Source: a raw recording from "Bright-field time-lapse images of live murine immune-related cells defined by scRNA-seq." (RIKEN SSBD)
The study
Single live mouse cells were filmed in bright field, then isolated by an automated cell picker and profiled by single-cell RNA sequencing, which gave each cell its type. One set covers three cell lines (T cell, leukemia, hematopoietic progenitor), the other primary blood CD4+ T, CD8+ T and B cells.

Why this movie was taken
It is one recording of many, made so that each cell's live images can be paired with its sequencing-defined type; it was not chosen for any event. It shows one cell of the T cell line, imaged in a mixture of the three lines (inferred from the file name). Greyscale transmitted light, Nikon Ti2-E, 20x objective, one focal plane, no fluorescent marker; brightness is optical contrast and depends on focus. 30 frames, 1 min apart, 0 to 29 min. Field 32 x 32 µm, enlarged fourfold from 100 x 100 pixels (0.08 µm per pixel as shown), so fine detail is limited. The crop appears re-centred on the cell, so travel cannot be read. No treatment or control is recorded; medium, temperature and substrate are unknown.

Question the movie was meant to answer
What do the outline, size and internal bright-field texture of a live cell of this type look like, and do they change over 29 minutes?

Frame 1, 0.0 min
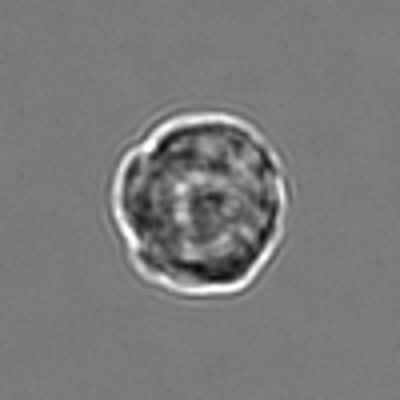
This is a single mouse cell from a T cell line, a proliferating relative of the lymphocyte. A large nucleus typically fills most of such a cell, leaving a thin shell of cytoplasm with mitochondria and vesicles. Under the membrane, a cortex of actin and myosin sets the shape: tension rounds the cell, while local actin assembly or weakening of the membrane–cortex attachment lets ruffles or blebs bulge out. Nothing is labelled and no stimulus is recorded, so the movie probes how much this cell's outline, size and texture vary on their own over 29 minutes, as a live counterpart to its RNA-defined type.

The cell is now rounded and apparently intact, with a continuous, sharp boundary and no long protrusion or polarised tail. It is about 13 to 14 µm across, larger than a resting blood T cell usually is and in keeping with a growing line. Its cortex is not uniformly tense: low, broad lobes meet at a notch on one flank and a shallower dent nearby, probably ruffles or shallow blebs, though one frame cannot show whether they move. The interior is coarsely granular, with a broken ring around a darker centre. That might be nuclear structure, but in a single plane overlapping organelles or defocus could produce it. No cleavage furrow or aligned chromosomes can be recognised.

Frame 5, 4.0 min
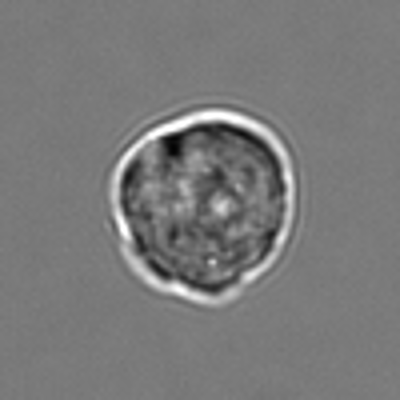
The cell's surface is active, and the uneven outline at the start was motion, not fixed shape. By 1 min a pale, granule-poor crescent 1.5 to 2 µm deep occupies the notched flank, set off from the granular body by a sharp dark line. The outer edge there has barely moved, by a few tenths of a micrometre at most, so membrane has not clearly been pushed out. The granular body may have drawn back inside a lobe that was already present, leaving cytosol beneath the membrane as in a bleb. The crescent's faint rim also allows a thin ruffle or a focus change. On another flank the edge splits at a slit about 0.75 µm deep, with one strip of rim ending freely, as if a fold overlapped the cell body. By 3 min both sites are smooth, as expected if contractile cortex re-formed, while a small bump has appeared on another side. By 4 min two low swellings occupy that side. One-minute sampling cannot separate travelling activity from new bulges or rotation.

The cell's projected area grows by about 11% over these four minutes, as if it flattened or swelled, though focus may contribute. The ring and darker centre persist to 2 min, then give way to finer granules, through rearrangement, rolling or focus. The cell shows no shrinkage or break-up to suggest apoptosis.

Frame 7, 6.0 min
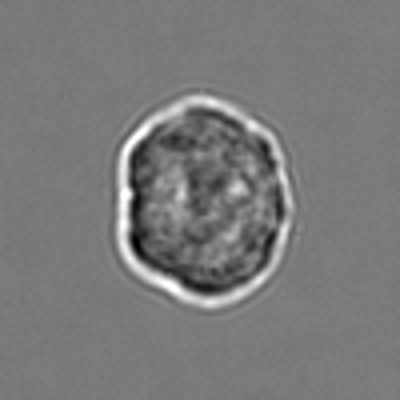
The cell's cortex now deforms around the whole perimeter, not on one flank at a time, and the cell body lengthens slightly. At 5 min broad lobes meet at shallow angles, and two indentations face each other across the middle, one sharp and one shallow. By 6 min the sharp one has opened out and only a slight nick remains opposite. Paired dents can suggest a cleavage furrow, but a furrow would keep tightening, so these are more likely brief folds between neighbouring swellings, where cortex stays taut or is pulling back in.

The cell has meanwhile gone from nearly round to about a fifth longer than wide. Its projected area has risen by about 6% in these two minutes and 17% since the start, so it has probably flattened, tilted or swollen as well as changed shape, unless focus accounts for the gain. Uneven cortical tension could push cytoplasm toward the ends, though a tilt or roll of the cell would look similar. The granules have rearranged too, and a darker centre between two bright patches is visible again. That favours a moving interior or a shifting focal plane over lasting loss of the earlier structure. No leading edge or tail has formed.

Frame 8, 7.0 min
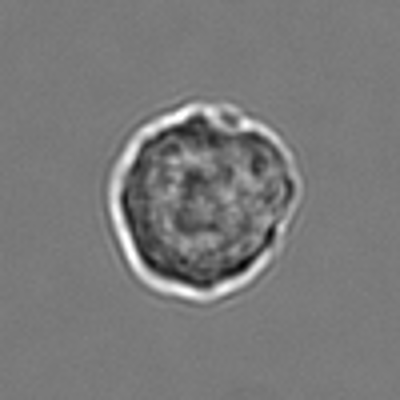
The cell has lost its elongation within a minute and is nearly as wide as long again, with little change in projected area. That argues against a stable polarised axis or a division axis, and fits either a brief imbalance in cortical tension that evened out or a cell that rolled to show another face.

Its surface stays active on a smaller scale. A new bump about 2 µm wide, a bright rim around a darker core, sits at one end where the granular body dips inward. It could be a small bleb held outside the cortex or a ruffle folded back on itself; without a membrane or actin label the two look alike. On a neighbouring flank, a broad lobe ends at a sharp notch, probably where a swelling meets cortex that is still taut.

The bright patches flanking the centre have broken into finer mottling, and a small dark spot, possibly a vesicle, shows near the edge. Organelle movement, rolling or focus could each explain this.

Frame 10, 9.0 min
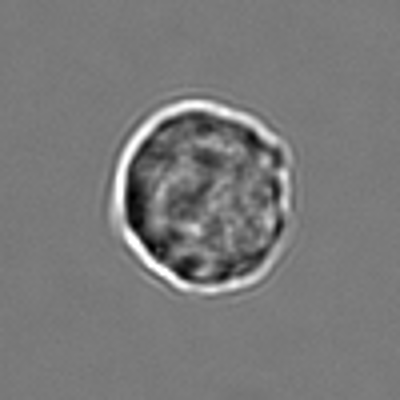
The cell takes back one set of surface bulges as others form, so its cortex is still being locally released and repaired. The small bump seen at 7 min is gone by 8 min, which suggests a structure lasting a minute or so. At 8 min a broad lobe caps one end, with a pale, granule-poor shelf beside it and a thin crescent along another flank. The shelf fits a shallow bleb of cytosol ahead of the organelles, though a ruffle remains possible. By 9 min most of the outline is smooth, as expected if contractile cortex has re-formed there, and irregularity is concentrated on one flank around a small notch.

Mild elongation returns at 8 min and eases again, supporting passing shape fluctuation over lasting polarity. Inside, coarse dark and bright patches now lie on one side and finer granules on the other. Organelles may have shifted, but rolling or focus could also do this; no nuclear boundary can be assigned.

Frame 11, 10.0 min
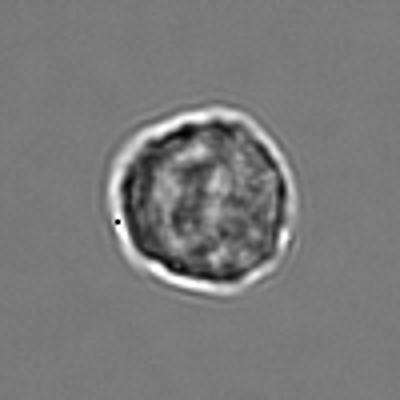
The cell turns in the plane of view by about 30° in this minute, carrying its contents with it. The dark central patch and the pale bands beside it match those of 9 min once that turn is allowed for, far better than they do without it. Nothing in the movie reports the cause; medium flow or uneven traction could spin a loosely held cell.

Turning alone does not explain the edge. It would have carried the 9 min notch farther along the same side, where the border is now straight, so that flank has smoothed, probably because contractile cortex has re-formed. Across the cell, the border is flattened and scalloped. A second dark line runs just inside and roughly parallel to the adjoining edge, enclosing a narrow strip. This could be a shallow bleb with the old cortex left behind it, or a low ruffle or fold seen from above. A small kink also marks the rim farther round from the smoothed flank.

The cell is nearly round, with little change in projected area, which further weakens the case for lasting polarity. Because the pale and dark pattern turned as a unit, it is a structure inside the cell and not only a focus effect, but it cannot be identified as the nucleus.

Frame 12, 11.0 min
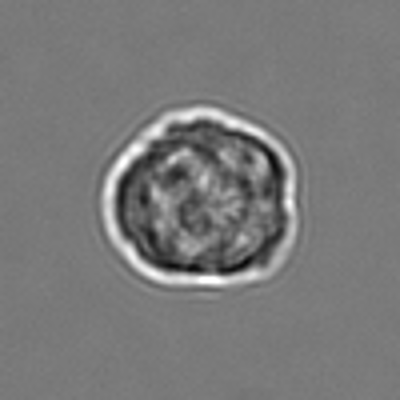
The cell turns again in the same sense by about 25°, edge and contents together, so part of what looks new on its surface has been carried round. The small notch beside the formerly continuous flank lies where the kink of 10 min would arrive after that turn, and need not mean that repaired cortex has yielded again. A thin shelf outside a dark line lies next to it.

One feature goes beyond rotation. Beside the border that was scalloped at 10 min, a smooth, granule-poor cap about 1 to 1.5 µm deep now lies outside a dark arc that bounds the granular body. This fits a shallow bleb, with cytosol filling the space while old cortex or packed organelles mark its base, though a ruffle seen from above would look similar.

The cell also becomes about a tenth longer than wide, roughly across the direction of the cap, with little change in projected area. Uneven cortical tension could do this, as could a slight tilt. The pale patches break into smaller spots and fine streaks appear off-centre. At this resolution the streaks cannot be read as a spindle, and shifted organelles or focus are likelier.

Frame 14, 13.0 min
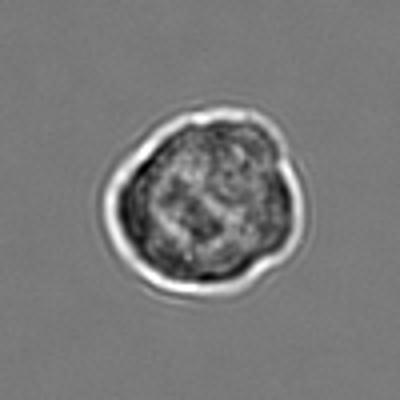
The cell clears the cap and the shelf within a minute, then turns as a whole. By 12 min the edge is mostly continuous with blunt corners, as expected if contractile cortex has re-formed beneath the membrane, and this step involves little turning.

Between 12 and 13 min the cell rotates by about 20 to 30° in the same sense as before, and its outline at 13 min closely matches the 12 min outline turned by that amount. The rounded lobe about 7 µm across that now stands beside a sharp notch is therefore mostly a blunt corner carried round, with the notch deepened. It contains granules, unlike the earlier pale caps, so organelles fill it as they fill the rest of the body. A second dent lies farther along the same side. The dents do not face each other, so they do not suggest a cleavage furrow.

The cell stays about a tenth longer than wide in all three frames, and its long axis turns with the outline at 13 min. The elongation has therefore lasted at least three minutes and belongs to the cell, not to a fixed direction in the dish. A dark patch stays just off-centre, flanked by pale bands, and turns with the rest. That fits spinning in the plane better than rolling over, but the patch cannot be identified as nucleus.

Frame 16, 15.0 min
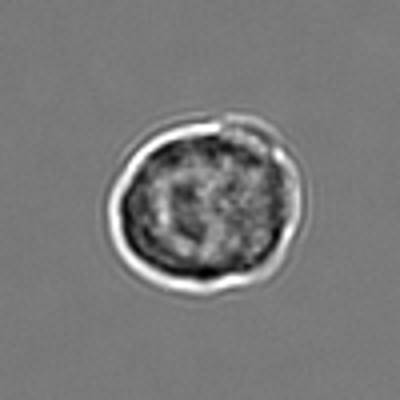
The cell releases its surface again where it has just recovered, so the same stretch of cortex seems to yield repeatedly. The granule-filled lobe of 13 min blends into a broad, smooth flank by 14 min and its sharp notch is gone, as expected if tension evened out, while the second dent of 13 min stays close to its place. By 15 min a granule-poor cap, about 5 to 6 µm long and 1 µm deep, lies over part of the smoothed flank, with a dark border marking the granular body beneath. Cytosol has probably entered a shallow bleb without the organelles. The cap's outer edge is much fainter than the rest of the rim, however, so it may be thin, which keeps a ruffle plausible. A narrow pale shelf also borders the neighbouring flank.

The cell is now about 15% longer than wide, continuing the elongation of 11 to 13 min, and its projected area has dropped by about 7% since 13 min. It has drawn in or changed tilt while holding one long axis, although no front or tail has formed.

The off-centre dark patch persists, looking like a disc nearly 3 µm wide at 14 min and less regular at 15 min. A nucleolus or vacuole is possible, but focus prevents identification. Its continued presence while the edge remodels suggests the cell is deforming locally rather than rolling over.

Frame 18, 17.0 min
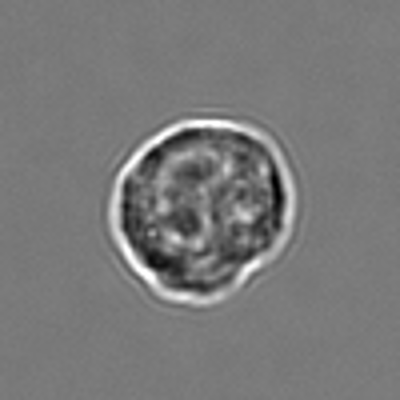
The cell closes the cap seen at 15 min within a minute, then gives way on the far side, so the weak point in its cortex has moved. At 16 min the edge is continuous where the cap had been and the cell has rounded up, losing most of the elongation it had held since 11 min. That fits actin–myosin re-forming beneath the membrane and tension evening out. In other cells bleb retraction takes a minute or two [PMC4632591]. In killer T cells depleted of Arp3, blebs expanded in about 19 s and retracted in about 32 s, while control T cells made lamellipodia and no blebs [PMC7028084]. A whole bleb could therefore fit between two frames here, and a ruffle stays a serious alternative.

By 17 min a lobe about 7 µm wide, bounded by two notches, bulges from the opposite flank. It holds curved bands and granules, so cytoplasm and organelles have probably entered together. The notches flank one lobe rather than facing each other across the cell's middle, so they do not suggest cleavage.

Inside, a bright speck, perhaps a droplet or vesicle, holds its place from 16 to 17 min, favouring local deformation over rolling. The dark patch now looks like two within a pale outline, possibly nucleoli, though a focus shift could separate them.

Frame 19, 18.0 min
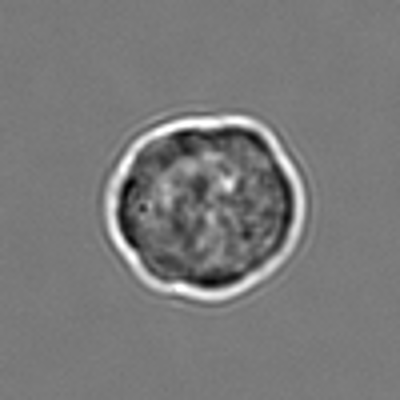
The cell draws its 17 min lobe back into the body within a minute, and the deformation spreads into several low swellings around the perimeter. The deep notch on one side of the lobe has opened into a gentle slope. Only a small kink remains near the other, as expected if re-formed cortex pulled the membrane in, or if pressure evened out. Shallow dents now also mark the opposite flank and a neighbouring one, with no pale cap between membrane and granules. This looks more like uneven tension along an attached cortex than membrane peeling off it, though low blebs could be missed.

The cell spreads as the lobe goes in. It is about 1 µm wider across the old lobe's axis and its projected area is about 9% larger, the biggest one-minute gain so far. Cytoplasm moving sideways from the lobe would not by itself enlarge the outline, so the cell has probably flattened or tilted, or focus has shifted. The rim is brighter but no thicker. The paired dark patches and their pale outline have dissolved into finer mottling, which weakens the nucleoli reading. The bright speck is gone, and a dark dot lies about 2 µm away, either the same vesicle displaced and defocused or another one.

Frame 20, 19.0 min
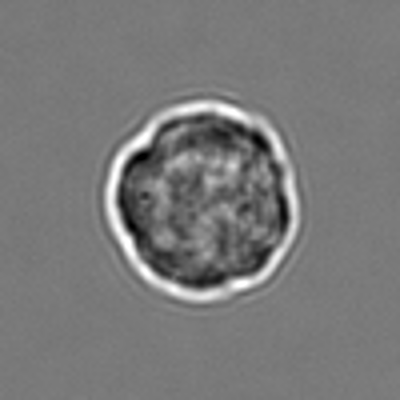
The cell pushes out a new granule-bearing lobe on the side that was nearly flat at 18 min, so cortical yielding has moved again. The lobe is about 8 µm wide and stands roughly 1 µm beyond the former edge, between a clear notch and a kink. A smaller swelling lies beyond the kink. Texture reaches close to the membrane and no wide pale cap separates the two, so cytoplasm has probably entered with its organelles, as at 13 and 17 min.

The dark dot near one flank persists and shifts about 1 µm toward the lobe's side. A bright central patch appears to shift the same way while the opposite cell border stays put. That fits contents being pushed toward a locally relaxed cortex, though a small roll could carry them similarly. The cell is now slightly longer toward the lobe and slightly narrower across it, reversing the widening at 18 min. The dents opposite have partly smoothed, and a shallow notch has formed nearby. It does not form a furrow with the lobe's notch.

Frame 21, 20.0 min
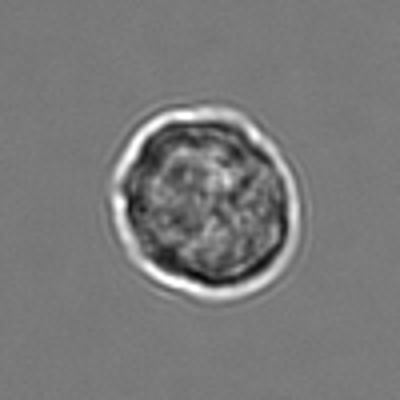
The cell draws its 19 min lobe back within a minute, and its contents may follow. The lobe's crown flattens and drops about 0.5 µm, one shoulder draws in by about 0.8 µm, its clear notch opens into a gentle slope, and only the kink at its other end remains. The dark dot and the bright central patch, if they are the same structures, both move roughly 1 µm away from the retracting side, reversing their earlier shift. That fits re-formed, contracting cortex pushing cytoplasm back, but the finer texture no longer matches, so a small roll or a focus change is as likely.

The border opposite the lobe changes unevenly. One stretch draws in by about half a micrometre, while the shallow notch beside it has filled outward into a smooth flank. A dark, granule-poor band there lies outside a thin arc bounding the granular body. It may be a shallow bleb receiving displaced cytosol, but edge contrast from a focus change could mimic it. A small new notch on the flank by the dot suggests that cortical tension remains uneven.

The cell is less round than at 19 min, now about a tenth longer along an oblique axis toward the filled-out flank, and about 6% smaller in projection. Tension has therefore not simply evened out.

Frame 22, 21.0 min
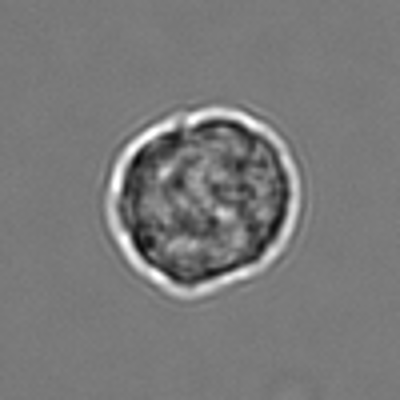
The cell pulls in the flank that had held the dark, granule-poor band at 20 min. Its border moves inward by about 1 µm, the flank flattens, and a blunt corner is left at one end, while the band thins to an ordinary edge. This suggests a shallow bleb reclaimed by contracting cortex, although focus could still have contributed to the band.

On the opposite side, a sharp notch now cuts the rim beside a low lobe about 6 µm wide, on the side that bulged at 19 min. The crown has barely risen next to the notch, but the lobe's far shoulder has moved out by up to 0.8 µm. The notch therefore looks like a local fold or tight spot, while the shoulder may have taken cytoplasm displaced from the flattening flank. With one border pulled in and another pushed out, the slight long axis swings by about 80°. The flank notch near the dot has softened, and a thin pale shelf there may be another shallow bleb.

If they are the same structures, the dark dot and bright patch have moved almost 3 µm away from the notch, toward the flattening flank. Cortical pushing explains that poorly, so a partial roll is now more plausible. Overall size is nearly unchanged.

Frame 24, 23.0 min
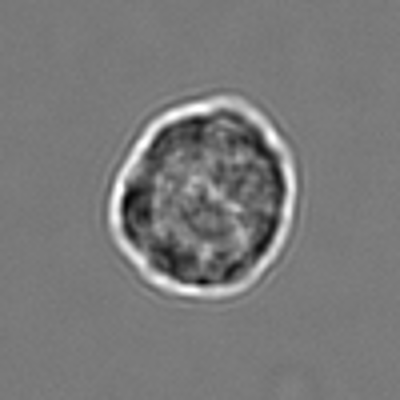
The cell's cortex keeps loosening and tightening in new places, and the direction of its slight elongation turns by about 50° within a minute. The sharp notch of 21 min is only a gentle kink by 22 min, and the blunt corner opposite has rounded off. New indentations then pinch two nearly opposite flanks. By 23 min one is smooth and the other opens into a shallow slope, so this pair was not a tightening cleavage furrow. The cell meanwhile goes from about 6% to about 12% longer than wide, along the new axis, with a low swelling at one end and little change in projected area. Shifting cortical tension could redistribute cytoplasm this way, though a tilt would look similar.

At 23 min a dark zone about 2 µm wide lies between the recently notched flank and a pale inner line. It could be cytosol or crowded organelles beside the nucleus, but focus prevents identification. The earlier dark dot can no longer be followed, so the roll suggested at 21 min remains untested.

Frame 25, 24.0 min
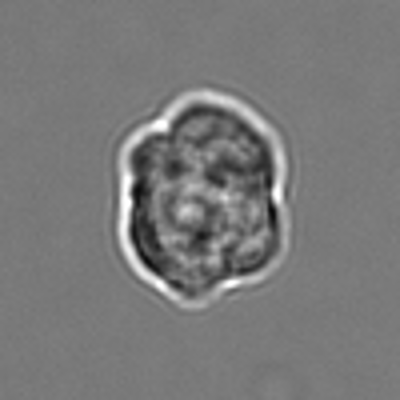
The cell makes its strongest shape change so far: its cortex yields in several places at once while tightening between them. Within a minute it goes from about 12% to nearly 25% longer than wide, and the long axis turns by about 20°. The sides draw in by a total of about 1 µm and both ends together extend by about 1.5 µm. Projected area changes little, so cytoplasm was probably squeezed along the long axis, though a tilt could add to the effect.

One end is now a broad lobe about 8 to 9 µm wide, set off by a deep notch. The other has a blunt tip and, beyond a second indentation, a side lobe. Texture fills all of these, so organelles have probably entered with the cytosol. The dark zone along one flank persists, which argues against a large roll.

Shallow dents also face each other across the middle. Earlier pairs vanished, so transient tension is likelier than cleavage, but one frame cannot exclude an early furrow. Inside, a bright spot within a dark ring about 3 µm wide remains unidentified.

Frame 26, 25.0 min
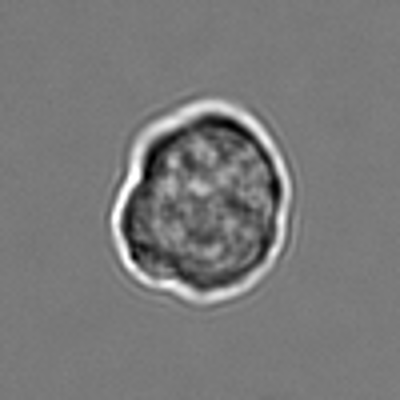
The cell relaxes part of its 24 min elongation within a minute, so the facing dents were not a tightening cleavage furrow. Its ends draw in by about 1.3 µm in total and its sides spread by about 0.7 µm, leaving it still about 15% longer than wide and about 6% smaller in projection. This fits cortical tension partly evening out and cytoplasm flowing back toward the middle, though a tilt could contribute and would help explain the smaller outline.

Recovery is uneven. The deep notch beside the broad end lobe opens into a shallow slope, and the blunt tip and side lobe at the other end merge into a rounded border. One of the facing dents almost flattens, while a notch near the other now bounds a new lobe about 8 to 9 µm wide. Fine granules occupy that lobe where the flank had been dark, so organelles have probably entered with the cytosol. The loss of that dark zone also weakens its use as evidence against rolling. The ringed bright spot is no longer recognisable, through movement or focus.

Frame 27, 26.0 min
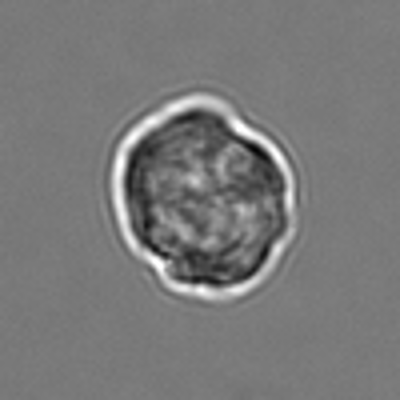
The cell takes up the lobe that formed beside the notch at 25 min and indents elsewhere within a minute, so its cortex keeps loosening and tightening locally. The notch has filled outward by about 1 µm into a smooth flank, while the lobe's far end draws in by about 1.5 µm to a sharp new notch. This fits tension relaxing at one end and contracting cortex pushing cytoplasm away from the other. A dark line now lies 1 to 1.5 µm inside the smooth flank, possibly old cortex beneath a shallow bleb, or a fold.

Another notch cuts the opposite flank, drawn in by about 1 µm. The two face each other, but the line joining them runs obliquely to the long axis, and earlier pairs vanished, so cleavage is unlikely, though one frame cannot exclude it. A low bump about 3 µm wide also bulges on a neighbouring side.

The cell keeps its elongation of about 15% and its projected area, but the long axis has turned by roughly 40° as the borders moved. The bright central patch, if the same structure, barely moves, favouring local remodelling over a large roll. A pale ring near the new notch cannot be identified.

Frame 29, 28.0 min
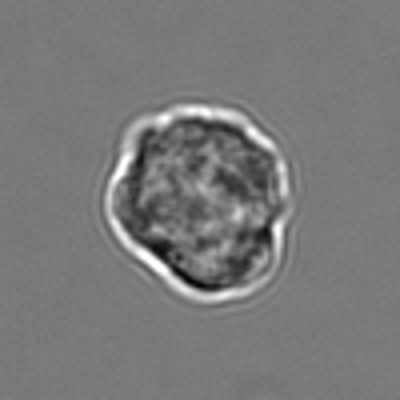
The cell resolves one pattern of uneven tension and develops another, with smaller swellings around more of its edge. By 27 min the sharp notch left at 26 min has become a nearly straight flank, and the one opposite has opened into a gentle slope, so that pair was not cleavage. The low bump has merged into a broad lobe; a neighbouring dent deepens to set off an end lobe about 8 µm wide.

By 28 min that dent is still sharp but lies almost 3 µm farther along the edge. A bright patch beside it, if the same one, shifts about 2 µm the same way, although the rest of the texture cannot be matched between the two frames. Contracting cortex may have travelled, but a partial roll could move both and would also explain the changed interior.

Granule-poor pockets now lie beyond dark lines in the end lobe and on the opposite flank, fitting cytosol-filled blebs whose bases are marked by old cortex or organelles. The end-lobe pocket has a faint rim, so a thin ruffle remains possible. The cell is no rounder: it stays 13 to 14% longer than wide along much the same axis as at 26 min, with little change in projected area. It holds an axis for some minutes, but has formed no front or tail.

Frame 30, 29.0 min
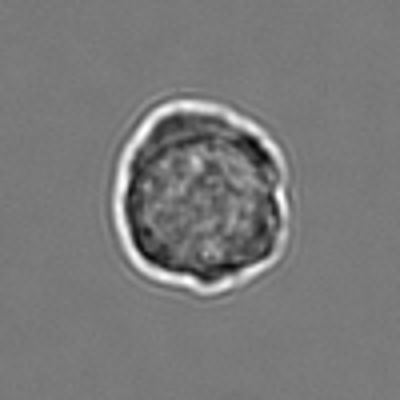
The cell ends the recording still remodelling its cortex: it reclaims several swellings within a minute and yields at a new site. The flank that held a granule-poor pocket at 28 min is now smooth, and the end lobe with the faint rim has largely drawn in, leaving a small blunt bump about 2 to 3 µm wide. Contracting cortex has probably pulled both back.

At the other end, a smooth granule-poor cap about 8 µm wide and 2 µm deep lies outside a dark arc. It is deeper than the earlier caps and fits cytosol filling a bleb, with old cortex or packed organelles at its base. A focus shift could also have revealed the edge of the nucleus or granular body there.

The sharp dent has apparently shifted another 3 µm along the edge. A dark dot, if the same one, moves the opposite way around the cell, so simple in-plane rotation does not explain both. Both move toward the end with the cap, as a partial roll would carry them, and the interior texture no longer resembles that of 28 min. Over 29 minutes the outline and texture vary by the minute, and projected area wanders by up to about a fifth, ending 7% above its starting value. The cell shows no lasting polarity, visible cleavage or break-up.

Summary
This T-line cell continually remodels its surface without forming a front or tail. The likely machinery is an actin–myosin cortex under tension: where it weakens or detaches, internal pressure pushes membrane or cytoplasm outward, and re-formed contractile cortex draws it back. No cortex marker was imaged, so this is inferred from shape and timing.

Granule-poor crescents or caps, probably shallow blebs or ruffles, appeared at 1, 11 and 15 min, and most were gone within one or two minutes. Broader granule-bearing lobes formed at 17 and 19 min and were drawn in about a minute later, so organelles probably moved with the cytosol. Between 9 and 13 min the cell turned in the plane in three steps of about 20 to 30°, outline and contents together; the 13 min lobe was largely a corner carried round. It elongated by about a fifth at 6 min, by 10 to 15% from 11 to 15 min, and by nearly 25% at 24 min, and stayed 13 to 16% elongated to 28 min. Facing dents always disappeared. The movie ends with a cap about 2 µm deep. The cell showed no cleavage, lasting polarity or break-up.

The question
The movie answers partly. The outline is rounded but lobed and notched, with a mean diameter of 13.5 to 15 µm. One frame's outline predicts the next only weakly and that of five minutes later hardly at all. Projected area rises about 17% from 0 to 6 min, falls by 16 min, peaks at 19 min about 19% above the start, and ends 7% above it. Inner and outer edges give the same trend, so a thicker rim is not the cause, but focus or tilt may be. Texture shifts between pale patches around a darker centre and finer mottling. Several steps (3, 18, 21, 28, 29 min) leave no recognisable texture, so organelle movement, rolling and focus cannot be separated there, and the nucleus is not identified. One cell cannot define its type: of three other T-line cells viewed, two were similarly lobed and one stayed nearly round with a much smoother edge.

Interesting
1. The cell makes granule-poor caps (11, 15, 29 min) and granule-bearing lobes (17, 19 min). They could reflect membrane detachment versus yielding of attached cortex. T-cell blebs can rise and fall in under a minute when Arp3 is depleted, while control T cells made lamellipodia instead [PMC7028084], so this movie is too slow to decide. Confidence is moderate that they look different, low on mechanism. Test: film membrane and F-actin markers every few seconds, with mild myosin or ezrin inhibition.

2. The cell spins in the plane (9 to 13 min) and holds a weak long axis for several minutes (11 to 15, 23 to 28 min) without building a front. It may be poorly adhered. A leukemia-line cell from the same data set kept a thick tail in most frames, so polarity would have been visible. Confidence is high for the turning, low for its cause. Test: compare uncoated with ICAM-1-coated surfaces, tracking beads in the medium to detect flow.

3. Projected area varies by a fifth. The cell may flatten, change volume or drift in focus. Confidence is high in the measurement, low in the cause. Test: focus-locked z-stacks or fluorescence-exclusion volume measurement.

